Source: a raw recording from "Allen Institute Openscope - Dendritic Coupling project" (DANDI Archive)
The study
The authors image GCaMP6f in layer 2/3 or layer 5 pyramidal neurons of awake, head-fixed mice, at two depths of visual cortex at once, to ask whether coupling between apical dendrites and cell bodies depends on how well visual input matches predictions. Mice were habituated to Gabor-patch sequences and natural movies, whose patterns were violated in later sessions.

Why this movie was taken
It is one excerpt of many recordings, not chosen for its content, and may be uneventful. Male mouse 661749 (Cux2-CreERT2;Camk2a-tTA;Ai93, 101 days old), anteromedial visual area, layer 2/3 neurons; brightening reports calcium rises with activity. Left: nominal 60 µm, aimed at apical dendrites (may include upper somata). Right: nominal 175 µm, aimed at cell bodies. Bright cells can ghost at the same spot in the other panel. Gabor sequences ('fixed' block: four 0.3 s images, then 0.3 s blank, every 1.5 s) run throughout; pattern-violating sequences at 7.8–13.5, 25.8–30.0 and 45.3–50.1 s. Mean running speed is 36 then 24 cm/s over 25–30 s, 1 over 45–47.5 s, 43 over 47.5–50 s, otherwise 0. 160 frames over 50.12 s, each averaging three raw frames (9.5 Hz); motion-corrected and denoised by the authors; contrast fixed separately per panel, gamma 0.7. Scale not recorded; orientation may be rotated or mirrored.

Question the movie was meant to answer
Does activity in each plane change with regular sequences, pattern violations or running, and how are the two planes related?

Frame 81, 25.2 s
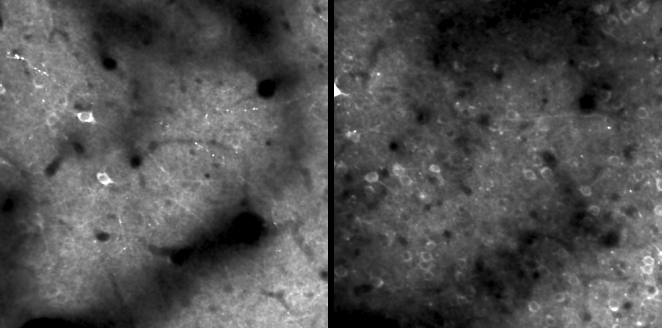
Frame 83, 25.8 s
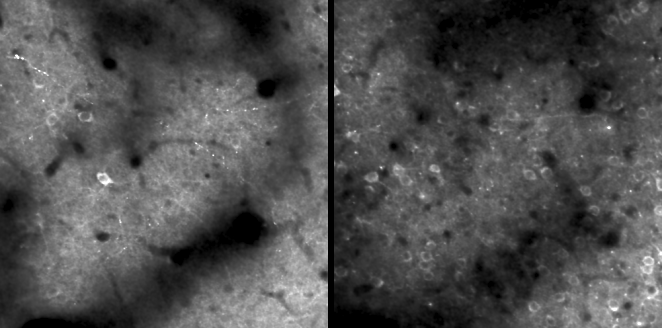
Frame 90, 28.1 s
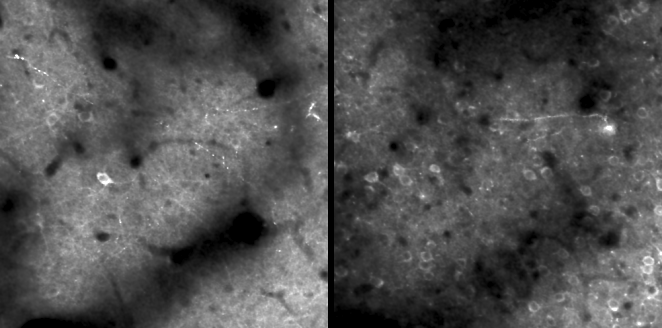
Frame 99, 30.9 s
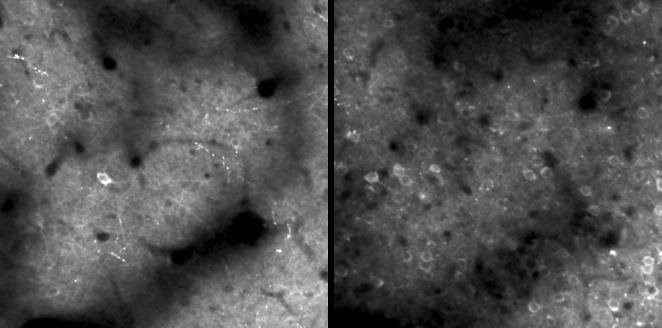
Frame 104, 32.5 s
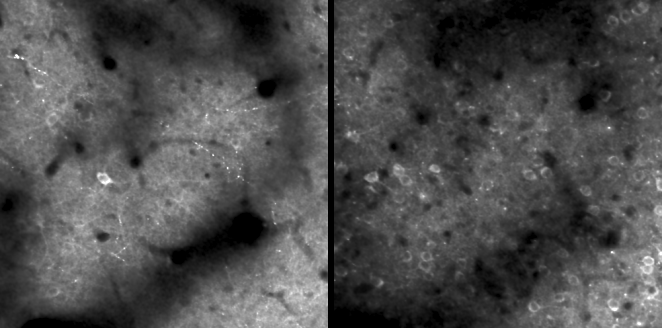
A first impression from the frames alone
All three candidate tuft-trunk pairs lean in the same direction, and a large vessel appears to shift the same way between depths. Seen: in each pair the shallow process lies to the same side and the same way up from its deep partner, by roughly 8-13% of the panel width judged by eye. The large round vessel that seems to be cut in both planes is displaced in that same general direction, by about 6%. Established: penetrating vessels and apical dendrites both run roughly perpendicular to the pia, so a tilted imaging axis should shift both in a common direction. Inference: the offset, which the notes treated as a weakness, is what one cell cut at two depths would give, so it strengthens all three pairings. It also raises a problem. The 31.2 s spot, called the best evidence because it sits at nearly the same place in both planes, is not shifted as a tilted trunk should be. It may therefore be a strong ghost, or an unusually vertical trunk, while the shifted process beside it is the better tuft candidate. Three pairs are few, and a common direction could be chance.

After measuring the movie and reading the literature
Paired signals at two depths share one slant
In one patch of one mouse's cortex, deep and shallow signals that flash together are mostly offset to the side towards which the one clearly matched vessel leans, on two days, which fits single slanted nerve cells cut at two depths, though no cell was traced from one depth to the other.

What is missing comes first. No cell can be traced between the planes, only 1 vessel in this field matches securely, and in V1 of the same mouse the vessel's lean did not predict the pairs (3 of 6). So tilt as a cause is untested.

The reader's three pairs are real (3 of 3). Each shallow process peaks with its deep partner to within a frame or so, far above noise and without motion. Offsets are (+38,-17), (+6,-30) and (+10,-23) px: all up and right, as the vessel is (about +13,-9 to -14), but spread over about 55 degrees. The first deep body is soma-like with horizontal dendrites, not a plain trunk. All three deep elements, not only the 31.2 s one, have a zero-shift copy. Copies cluster at (0,-1) px, as bleed-through should; the 31.2 s copy is unusually strong but clipped, so it stays ambiguous.

Searching every deep element gave displaced partners for 10 of 68, against 0.5 by shifted timing; 9 of 10 lie on the vessel's side (p=0.007). Without the three prompting pairs it is 6 of 7 and not significant (p=0.13). The stronger evidence is the same field a day earlier: 16 of 22, and 13 of 19 without cells shared with this movie (p=0.0008). Coactive partners within the deep plane do not lean significantly (8 of 18; 6 of 11), but they are about as common, so coactivity alone does not prove one neuron. Cell B appears re-found: 4 of 4 deep transients shared a day earlier, but 1 of 3 here.

Many pairs being single slanted neurons is the best reading (about 0.7). The claim covers one field in one mouse. Deep transients without shallow response are frequent here (9 of 22) and rarer the day before (6 of 42); false pairs, weak propagation or denoising could each cause this.

Processing: the planes are separate files, so denoising or motion correction should not create displaced coincident signals, but denoising can erase weak ones. Three-frame averaging limits timing to about 0.3 s. A 50 s excerpt gives few transients per cell, so correlations often rest on one or two. Display clipping distorts ghost ratios.

Correlated soma, trunk and tuft signals are established in traced layer 5 cells (PMC6974354). What remains is a possible matching aid from ordinary geometry.

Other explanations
(a) Ghost explains the displaced processes: ~3%. Ghosts sit at (0,-1) within about 1-2 px; the deep plane shows 23 units at the A and C process positions against 395-479 in the shallow plane.
(b) Chance timing: ~5% for the set (null 0.5 vs 10; 1.75 vs 22). Individual pairs may still be chance; C rests on 1 event and was not re-found.
(c) Different but synchronous neighbours: ~20%. For: deep-deep coactive partners are as common as deep-shallow ones (18 vs 10 in main; 11 vs 22 earlier day), though some of these are a cell's own dendrites. Against: neighbours should not lean to one side.
(d) Border truncation: ~5%. Border-aware nulls keep the bias in both AM movies, but not in the main movie once A, B, C are removed.
(e) Individual cell slants, or lateral displacement between the two panels' scans, rather than cortex tilt: ~20%. A pure panel offset is unlikely to move ghosts, which are at zero by construction, so it is NOT excluded by them; it would, however, shift all tissue equally.
(f) The 31.2 s spot is a true vertical trunk: ~30%. For: copy/deep slope 0.5 versus median 0.04 and 90th percentile 0.13 for this movie, and 0.42-0.63 in unclipped pixels. Against: clipped deep core, matching shape at (0,-2) with r=0.97, and signal falling to 102-117 between spot and process.

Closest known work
Nearest opened: PMC6974354 (passages). Two planes 170 um apart imaged semi-simultaneously in layer 5 V1 cells reconstructed from z-stacks. Same: shallow and deep compartments of one cell are highly correlated, with some transients missing distally. Differs: traced identity, layer 5, no field-wide slant. What is left as new is small: in one densely labelled layer 2/3 field, coactive cross-plane pairs lean to one side on two days and separate from a zero-shift ghost peak. Others opened by passages: PMC10860604 (same stimulus family, different neurons), PMC10192216 (within-plane ROI merging), PMC7001879 (layer 2/3 dendrites and somata compared as populations). Not opened, listings only: PMC12121936 (grouping ROIs of one neuron), PMC5078743 (vertical functional clustering in mouse V1).

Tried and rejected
Global cross-correlation of dark structure: peaks at or within about 2 px of zero in 6 of 6 movies, so it gives no tilt. More AM vessels: 1 secure of 14. V1 as confirmation: negative (3 of 6, p=0.33). Main movie without A, B, C: not significant (p=0.06 uniform null; p=0.13 border-aware). Within-plane control: as many partners (18 of 68; 11 of 92), no significant lean, though 0.064 on the earlier day. Pair C on the previous day: not re-found. Fixed ghost gain: ratios vary with clipping. Depth scaling (expected 0.83): A and B give about 0.66 and 0.9, too imprecise. One main-movie pair, deep (21,131), is probably false: 4 of its deep transients, including its largest, lack a shallow response.

